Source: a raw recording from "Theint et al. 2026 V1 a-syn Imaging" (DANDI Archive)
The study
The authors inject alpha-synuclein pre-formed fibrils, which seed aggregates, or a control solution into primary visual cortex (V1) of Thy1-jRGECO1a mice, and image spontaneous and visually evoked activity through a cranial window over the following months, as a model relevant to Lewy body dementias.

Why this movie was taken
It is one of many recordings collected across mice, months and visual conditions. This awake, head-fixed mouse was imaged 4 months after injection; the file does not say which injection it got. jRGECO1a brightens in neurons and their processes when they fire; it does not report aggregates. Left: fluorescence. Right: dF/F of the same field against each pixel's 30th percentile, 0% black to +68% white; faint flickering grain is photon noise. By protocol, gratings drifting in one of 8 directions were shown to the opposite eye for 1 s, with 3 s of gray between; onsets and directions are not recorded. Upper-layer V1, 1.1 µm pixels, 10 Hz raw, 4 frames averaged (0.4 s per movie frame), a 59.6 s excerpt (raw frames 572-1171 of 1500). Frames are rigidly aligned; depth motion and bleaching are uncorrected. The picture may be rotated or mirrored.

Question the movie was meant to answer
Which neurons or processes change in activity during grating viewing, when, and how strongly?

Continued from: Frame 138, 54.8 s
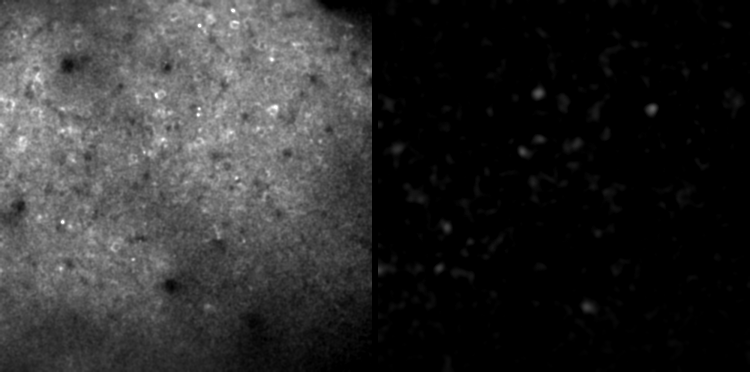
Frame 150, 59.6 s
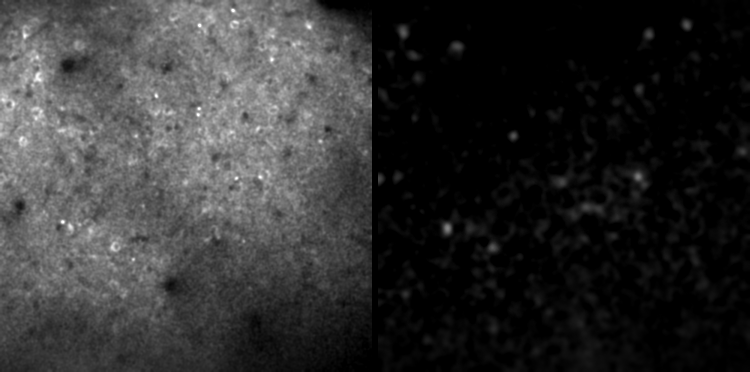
The network passes through one more broad rise and trough, ending in weak, scattered activity. At 55.6 s a neuron just above the soma level with the paired puncta brightens strongly beside it. By 56.4 s neuropil rises widely and another upper ring cell nears the dF/F ceiling, then is back to neuropil level by 56.8 s. The soma level with the paired puncta falls to baseline at 56.4-56.8 s and fires again at 57.2-57.6 s, when a second soma below the paired puncta also peaks.

In the 58.0 s trough, two ring cells shine against a sub-baseline background. One is the cell beside a bright punctum that stood out in the dips at 46.0, 53.2 and 54.8 s; both also appeared together in the dip at 6.0 s, exactly 13 grating cycles earlier. Each is bright for a single frame and gone by 58.4 s, and the adjacent punctum never changes. They may be neurons that fire when the rest of the network is quiet, perhaps at a fixed point in the stimulus cycle; a slight focal shift remains an alternative.

By 59.6 s the spot beside the bright punctum and the outlined lower ring cell are weakly active again. Neuropil is a few percent below reference in the upper field and about 2% above it at the lower edge, so activity is regionally uneven as the movie ends.

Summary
Spikes open calcium channels in V1 pyramidal cells; calcium brightens jRGECO1a, then pumps and exchangers clear it. In Thy1-jRGECO1a mice the signal halves in about 110-180 ms [PMC6181368], so neurons can seem to vanish within one 0.4 s frame. Known V1 tuning would let each grating recruit a sparse, direction-dependent subset, on top of spontaneous and arousal-driven firing.

Here activity stayed sparse and changed hands within seconds. From near quiet at 0.0 s, about a dozen somata stood out by 0.8 s. Individual neurons then reached the dF/F ceiling at different times, with clear bursts at 8.0, 14.4, 27.6, 33.2, 38.0, 48.8 and 52.0-52.4 s. Wider recruitment came at 0.8, 15.2, 33.2 and 49.2 s. Neuropil rose and fell with the network between about +13% and -15% of its reference, with troughs at 6.0, 10.0, 18.0 (the deepest), 42.0, 46.4, 54.8 and 58.0 s. Dark gaps and bright puncta kept their contrast through these swings, so they probably reflect shared input, not large movement through the focal plane; a small shift cannot be excluded. The movie ended with weak, scattered signals.

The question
The movie answers much of this. It shows which neurons changed and when: the side neuron at 27.6 s, the cell above the paired puncta at 14.4, 38.0 and 45.6 s, the upper ring cell at 11.6, 48.8-50.0, 52.4 and 54.0 s, and the lower ring cell, which was active for most of 3.2-15.6 s and again at 47-54 s. Strong bursts exceeded +68%, and some cells more than doubled, so true peaks are often unknown. A thin process joined to the bursting soma at 38.0 s is the best evidence for a dendrite.

Although onsets are unrecorded, activity follows the 4 s stimulus cycle: 29% of 133 brightening spots lock to it (at P < 0.05), against 2-5% for cycle lengths from 2.8 to 5.2 s. Two other mice watching gratings give 54% and 43%; two recordings without gratings give 0% and 4%. So a subset here is very probably visually paced, although field-wide neuropil follows the cycle only weakly. Which direction drove which cell, and the delay from onset, stay unknown, and nothing here bears on alpha-synuclein's effect.

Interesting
1. Some spots recur at a fixed point of the 4 s cycle. The lower-field row that flares at 51.6 s includes the close pair of 15.2 s, and its members favour the same 0.8 s of the cycle. Shared grating preference is likely (moderately sure). Stimulus logs would give directions and delays.

2. Deep neuropil troughs at 6.0, 10.0, 18.0, 42.0 and 58.0 s fall at the same cycle point. They could follow the end of the visual volley, with running or arousal setting their depth (moderately sure that they are neural). Running and pupil records, plus a calcium-independent label, would test this.

3. Two ring cells light up together only in the 6.0 and 58.0 s troughs, one of them in other troughs too, beside an unchanged punctum. They may prefer the gray screen or a quiet network, or lie just off the focal plane (low confidence). Volumetric imaging would decide.

